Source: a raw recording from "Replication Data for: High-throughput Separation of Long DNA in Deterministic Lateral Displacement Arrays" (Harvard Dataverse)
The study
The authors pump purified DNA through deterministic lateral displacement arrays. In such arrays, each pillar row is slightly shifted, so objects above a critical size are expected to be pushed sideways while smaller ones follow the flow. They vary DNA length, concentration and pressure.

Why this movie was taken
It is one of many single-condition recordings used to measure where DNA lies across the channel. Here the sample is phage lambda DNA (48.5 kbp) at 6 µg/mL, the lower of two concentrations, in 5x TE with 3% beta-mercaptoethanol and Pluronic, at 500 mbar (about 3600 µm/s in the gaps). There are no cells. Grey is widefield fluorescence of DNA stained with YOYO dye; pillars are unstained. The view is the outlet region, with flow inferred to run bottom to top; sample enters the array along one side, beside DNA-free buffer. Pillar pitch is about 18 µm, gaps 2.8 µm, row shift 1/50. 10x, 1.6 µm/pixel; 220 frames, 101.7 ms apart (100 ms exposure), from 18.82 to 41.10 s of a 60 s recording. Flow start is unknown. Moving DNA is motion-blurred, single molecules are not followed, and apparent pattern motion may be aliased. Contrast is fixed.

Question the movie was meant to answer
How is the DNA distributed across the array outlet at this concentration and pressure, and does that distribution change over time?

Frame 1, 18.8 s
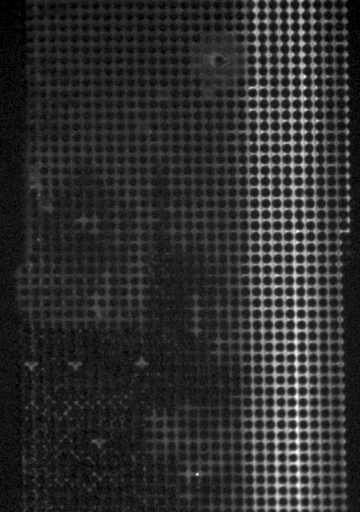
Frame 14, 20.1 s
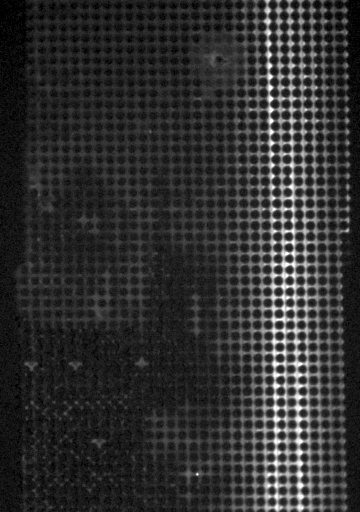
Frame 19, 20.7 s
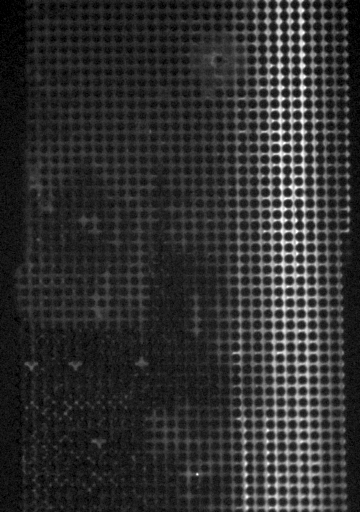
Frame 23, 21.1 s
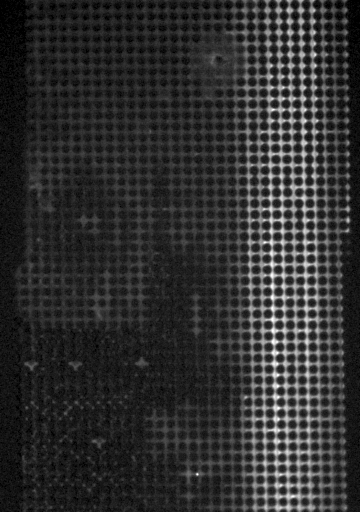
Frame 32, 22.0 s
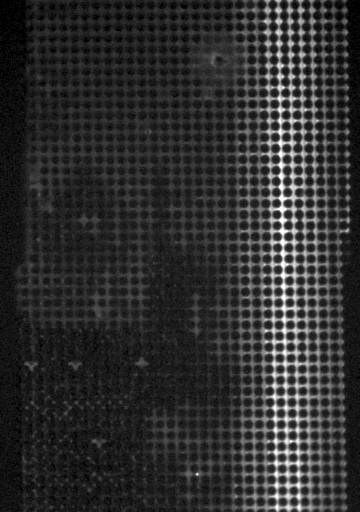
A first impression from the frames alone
Dilute lambda DNA never settles: its lateral profile is rewritten several times within 22 s, in flow order. Frames show shared lanes, one-lane cores, separate lines and nearly even bands replacing each other within tenths of a second, upstream first, with fronts at about 1000-1400 µm/s and no trend to steadiness. At 6 µg/mL the solution is well below overlap (background literature cited in the notes), where bulk elasticity should be weak, and inertia is negligible in micrometre gaps. Inference: either stretched DNA destabilises the flow at a lower concentration than expected, or the sample is delivered unevenly. The movie cannot separate these.

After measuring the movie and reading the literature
Dilute DNA stream flickers lane by lane
A dilute DNA stream leaving a micropillar array does not become steady during 22 seconds: single lanes brighten and dim by about 13-15%, but the stream as a whole barely moves, and most of the pattern is already present when it enters the view and is carried through, for reasons this movie cannot show.

What cannot be tested comes first: no inlet view, dye-only stream or low-pressure dilute run exists here, so the cause of the flicker stays open.

The first reader reported that dilute λ DNA never settles at the outlet of a sorting array. Within these 22 s that is right. Brightness varies by 13-15% rms across 10 lanes after noise removal, far above DNA-poor lanes, and as much in the last third as in the first. No duplicate frames, little saturation, no drift.

'The lateral profile is rewritten' is too strong. The centroid wanders by only 1.7 µm and total fluorescence varies by 5-6%. What changes is which of a few neighbouring lanes is brightest.

Nor is most of the change made in view. Of 35 bright events at the bottom, 35 are followed by a peak 0.7 mm downstream (chance 45%), and 8 of 8 lanes are predicted from upstream above every null, median R2 0.64; the reverse prediction fails. The offset of 0.7-0.9 column fits straight streamlines, at about 1.4 mm/s. Amplitude does not grow; it is lower at the top in 5 of 10 lanes. At 200 mbar prediction is weaker (R2 above 0.5 in 1 of 9 dilute and 5 of 15 concentrated lanes), so change within the view is not excluded there.

Where do the filaments come from? At 6 µg/mL the flicker is not weaker at 200 than at 500 mbar, even with blur matched, and at 200 mbar it is no stronger at 117 µg/mL than at 6 (one low concentration is inferred). Both count against bulk elasticity and favour DNA arriving unevenly. Three things count the other way: 117 µg/mL at 10 mbar is almost still, amplitude falls along the view in most lanes of the other flickering movies, so inlet structure might not survive, and the 200 mbar dilute movie has excess power at 0.6-1.5 Hz. Lanes also do not pulse together, so any uneven supply must be lane-scale.

The source paper plots this condition as averaged distributions (Figure 3B caption), reports instabilities for semidilute 166 kbp DNA and a mixture at 0.5-0.6 of overlap, and calls dilute 166 kbp streams stable. Later wave papers from the group work above overlap; elastic instability in dilute PEO is known in serpentine channels. Unsteady DNA streams are thus known; what is left is this dilute λ case, in 2 of 2 movies at 6 µg/mL. I put dilute elastic instability at 15-20%.

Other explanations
1. Elastic instability of dilute DNA upstream in the array (about 20%). For: high Deborah numbers quoted in the paper; quiet at 10 mbar; similar flicker at 117 µg/mL; dilute PEO unstable at 125 ppm, c* about 550 ppm (PMC5043144). The 200 mbar movie also has several frequencies above a 99% AR1 null (0.6-1.5 Hz), which could be read as a rhythm. Against: C/C* 0.065; no rise with pressure (500 vs 200) or concentration (6 vs 117); paper calls dilute T4 DNA stable up to 2 bar.
2. Generated within the view (under 5% as the main source): 35 of 35 events were tied to upstream ones and the reverse prediction failed.
3. Pump or pressure ripple (about 5%): neighbours correlate only 0.16 at zero lag, -0.11 to 0.08 beyond.
4. Fouling or shedding of stuck DNA upstream (about 10%): stuck spots are seen on the left; not testable here. 
5. Molecule counting noise (under 3%): my estimate is around 10^3 molecules per lane block, so a few percent; fluctuations last several frames.
6. Camera, bleaching, saturation (under 2%): flow-ordered delays, no drift, quiet DNA-poor lanes.
Processing: the excerpt is 22 of 60 s, so steadiness before or after is unknown. Exposure (100 ms) and row averaging blur and reduce contrast; they cannot create events that move in order. Smoothing of 0.5 px is far smaller than a lane. Widefield depth averaging could mimic lateral delay through slow and fast layers.

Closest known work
Nearest: PMC9611613 (opened), same dataset and device; unstable streams, but for semidilute 166 kbp DNA or a mixture at C/C* 0.5-0.6; says dilute 166 kbp is stable. What is left: an unsteady stream for λ DNA at C/C* 0.065, with a stationary centroid and lane-scale filaments carried through the view. 
PMC10603618 (opened, passages): λ DNA concentration waves in pillar arrays above overlap, De threshold about 100-200. Differs: far more concentrated, triangular pillars, device-wide ordered waves.
PMC10893274 (opened, passages): λ DNA at 400 µg/mL (C/C* about 4), regular waves with wavelengths of about 300 µm along flow in square arrays; same lab.
PMC5043144 (opened, passages): elastic instability in dilute PEO, 125 ppm against c* about 550 ppm. Same: below overlap; differs: serpentine channel, synthetic polymer, closer to overlap.
PMC5018825 (opened, passages): elastic instability of dilute polystyrene in elongational flow; no pillars.
PMC6412290 (opened, passages): multi-stream elastic turbulence, 1 wt% PEO.
PMC5430809 (abstract only): elastic turbulence in entangled DNA.
The lab's original wave paper (ref 11 of PMC10893274) was not found in the search.

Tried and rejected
- Global supply pulses: aligning lanes by lag raised summed CV only from 5.6 to 6.0%. This also speaks against the simplest form of uneven supply (the whole stream pulsing).
- Lateral meander of the whole stream: centroid sd 1.7 µm.
- Local rewriting: correlation within a pillar column falls to 0.44 over 697 µm, but it is 0.72 in the next column, so most of the loss is DNA crossing columns.
- Exposure blur as the reason for similar amplitude at 500 and 200 mbar: blur-matching did not change the order.
- Periodicity: in main only isolated frequencies (0.67 Hz, about 4 Hz) pass a 99% AR1 null; in the 200 mbar dilute movie ten or more between 0.6 and 1.5 Hz pass. Not pursued; a rhythm there is not excluded.
- Column slope for the 512-pixel movies in a check was wrong; refitted in a check. The lateral-delay figures I use come from the 360-pixel movies only.
- Speed at 10 mbar could not be measured, so that control is weak for slow patterns.

